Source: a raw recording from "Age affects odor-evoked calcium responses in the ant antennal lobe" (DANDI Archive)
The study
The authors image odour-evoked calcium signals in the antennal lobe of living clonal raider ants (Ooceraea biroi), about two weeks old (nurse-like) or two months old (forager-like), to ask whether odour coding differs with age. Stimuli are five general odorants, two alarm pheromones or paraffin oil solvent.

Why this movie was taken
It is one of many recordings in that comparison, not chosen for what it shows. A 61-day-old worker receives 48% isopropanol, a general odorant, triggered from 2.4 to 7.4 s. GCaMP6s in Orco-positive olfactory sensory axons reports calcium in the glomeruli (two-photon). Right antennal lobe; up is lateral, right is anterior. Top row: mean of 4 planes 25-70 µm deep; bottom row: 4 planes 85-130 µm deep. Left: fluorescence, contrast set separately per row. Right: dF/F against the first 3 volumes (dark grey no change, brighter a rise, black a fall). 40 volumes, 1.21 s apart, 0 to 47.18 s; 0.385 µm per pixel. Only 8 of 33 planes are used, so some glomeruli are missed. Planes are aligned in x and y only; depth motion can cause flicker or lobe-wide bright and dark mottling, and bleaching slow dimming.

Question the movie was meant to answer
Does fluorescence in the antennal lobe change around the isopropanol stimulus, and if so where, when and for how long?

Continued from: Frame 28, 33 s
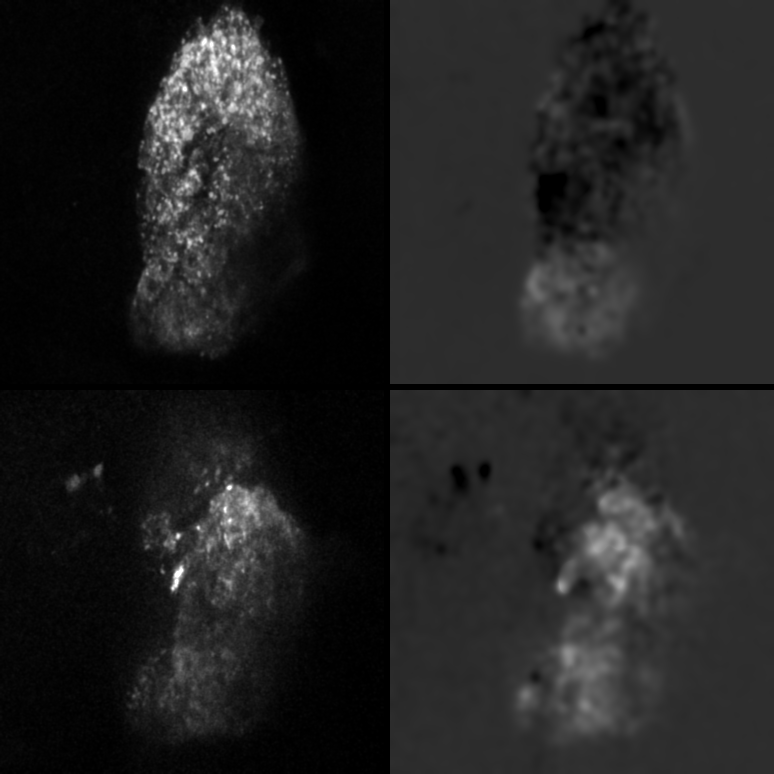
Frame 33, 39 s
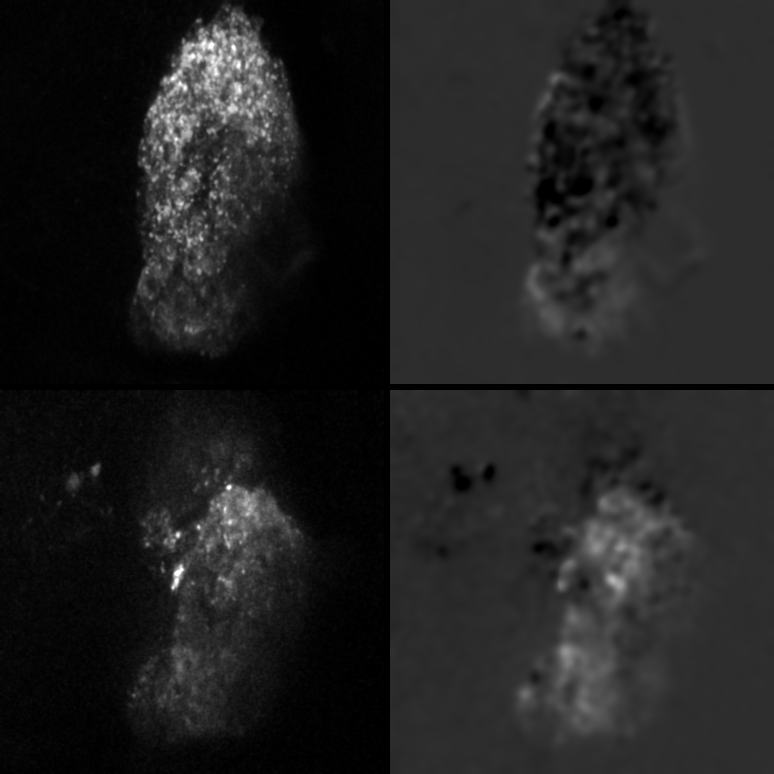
The isopropanol inputs are still winding down slowly, and the deep lateral-anterior axons keep some presynaptic calcium about 31 s after the odour trigger ended. Their foci dim in place between 34 and 39 s, two volumes with similar surrounding tissue, so part of the loss is probably real recovery. The focus at the medial edge of this group outlasts most of its neighbours. Its axons may be more sensitive or clear calcium more slowly, but it brightens abruptly at 39 s as the tissue shifts, so bright terminals moving into the planes probably contribute.

The deep region's lateral extension and the broader deep medial signal at 36-38 s are probably not renewed firing: puncta appear there in raw fluorescence at the same time, and both retract by 39 s, as at 16-17 s.

In the shallow medial lobe, the remaining glow thins to a posterior rim while dark mottling spreads into it. Fading input is plausible. The mottling in the lobe's middle grows sharper at 38 s without the average brightness there falling steadily, which points to motion rather than bleaching and means motion could account for more of the shallow loss than before.

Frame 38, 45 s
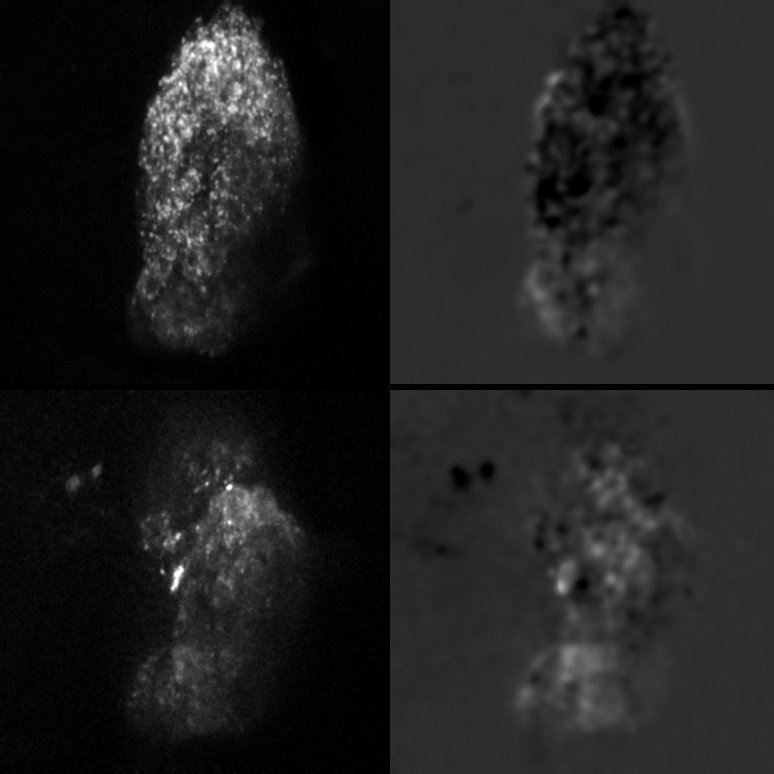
The deep lateral-anterior axons are approaching rest, though a little presynaptic calcium probably remains about 37 s after the odour trigger ended. Their glomerulus-sized foci thin into a faint, broken network. Volumes at similar deep tissue positions, 39 with 44 s and 40 with 45 s, both show the core dimmer, so recovery continues beneath the movement. The medial-edge focus dims from its 39 s brightness but stays brighter than its neighbours, holding near 50% above rest while they sink to about 10%. A signal that steady looks less like slowly recovering axons than like a bright structure now sitting in the planes.

The lateral extension appears at 40 s, retracts, and returns at 45 s with its raw puncta, again depth drift rather than new odour input. The deep medial signal declines less and, as a fraction of rest, now exceeds the lateral-anterior one. Its axons may recover more slowly, but its outline widens and narrows between volumes, so displaced terminals could be adding to it.

The shallow medial lobe keeps only a weak glow and posterior rim. With dark mottling persisting nearby, that remnant cannot be separated confidently from displacement.

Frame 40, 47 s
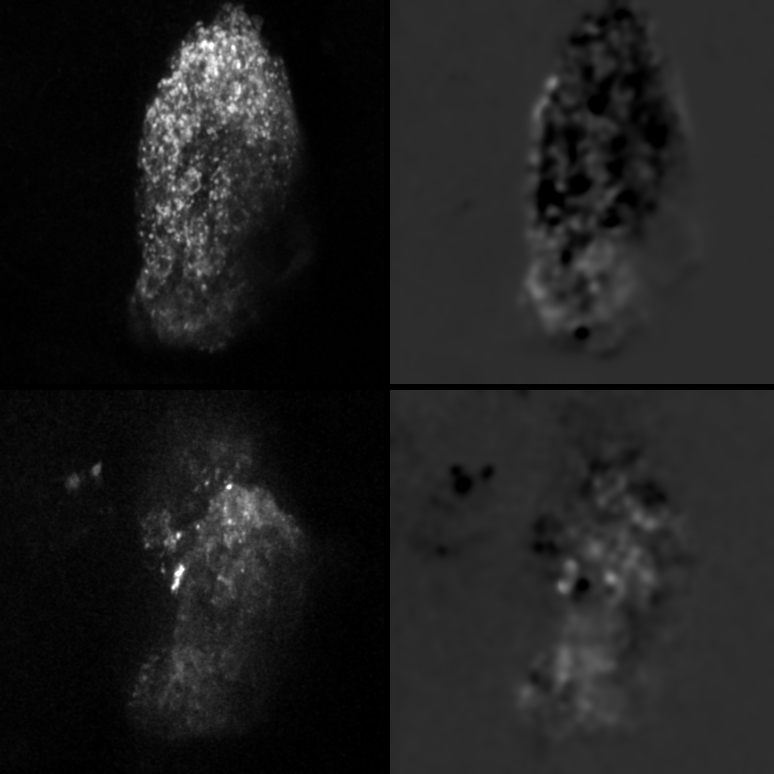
The isopropanol inputs are nearly back to rest, but recording ends, about 40 s after the odour trigger ended, before full recovery can be shown. The deep lateral-anterior terminals keep a few faint foci that change little over these two volumes, so any remaining calcium is falling slowly. Their lateral extension retracts and its raw puncta fade, again fitting depth drift. The deep medial signal dims by 47 s and loses its sharp edges, which weakens the 45 s idea that its axons recover more slowly, although movement may contribute.

In the shallow medial lobe, a round, glomerulus-sized patch brightens at 46 s and stays, near where the oval glomerulus responded. Renewed firing is unlikely, because dark mottling deepens abruptly through the rest of the shallow lobe in the same volume. Movement has more probably brought different terminals into the planes, so the oval glomerulus's earlier fading cannot be timed securely as recovery.

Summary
Odorant receptors, working with Orco, turn isopropanol into spikes in antennal sensory neurons, whose axons carry that input into antennal lobe glomeruli. GCaMP6s reports presynaptic calcium in these axons. At 0 s they were at rest. After the 2.4 s trigger, a faint deep rise appeared at about 3.6 s and became clear by 4.8-6 s. Deep lateral-anterior axons gained the most signal, filling a nearly continuous region by 8-10 s, while dimmer deep medial neuropil and at least two compact shallow medial glomeruli rose by at least a similar fraction of rest. The deep lateral-anterior signal peaked about 135% above rest at 10-14 s, began to fall by about 16 s, passed half its peak near 24 s and was faint at 47 s. The decline was smooth, with glomerulus-sized foci standing out as weaker terminals between them dropped back. Calcium probably fell as isopropanol cleared and firing tapered. Repeated tissue shifts rearranged puncta, so many brief changes, and the shallow lateral darkening, are poor evidence of firing or inhibition.

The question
Yes: fluorescence rises after isopropanol. Where: the 10 and 18 s frames show strong deep lateral-anterior signal, plus deep medial and compact shallow medial patches, against a nearly flat 0 s frame. When: the rise begins about 1-2 s after the trigger and peaks near 10-14 s. How long: the deep signal is about 60% of its peak at 22 s, a quarter at 33 s and only traces at 47 s. Full recovery is not shown, and bleaching may hide some of what remains. Shallow lateral responses and exact shallow medial timing remain unclear because of movement. A solvent recording from the same ant shows no comparable rise, so airflow is an unlikely cause. A second isopropanol recording from this ant repeats the deep lateral-anterior rise at about a quarter of the size, so place is more repeatable than strength.

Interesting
1. The deep response stays near its peak until about 7 s after the trigger ends and takes about 17 s to halve. Isopropanol may linger, or the neurons may keep firing. I am confident of the persistence, not its cause. Measuring odour at the antenna with a photoionisation detector while recording sensillum spikes would separate these.

2. Deep lateral-anterior inputs differ in timing: a pocket rises about one volume later than the band around it and reaches only about half its level, and some foci outlast their neighbours from 24 s. Receptors may differ in sensitivity, with weaker inputs recruited later and released sooner. I am moderately confident of the early lag, less of the late differences, because of movement. A concentration series, with glomeruli segmented in all planes over repeated trials, would test it.

3. Shallow medial glomeruli show puncta arranged in rings around dimmer centres, faintly at rest and clearly at 10 s. Sensory terminals may concentrate at the glomerular rim, as in most honeybee glomeruli, where the core lacks sensory endings (PMC3807565), leaving the core to other neurites. I am fairly confident of the rings, but they blur as tissue shifts. High-resolution imaging of fixed lobes with synaptic and projection-neuron labels would test this.

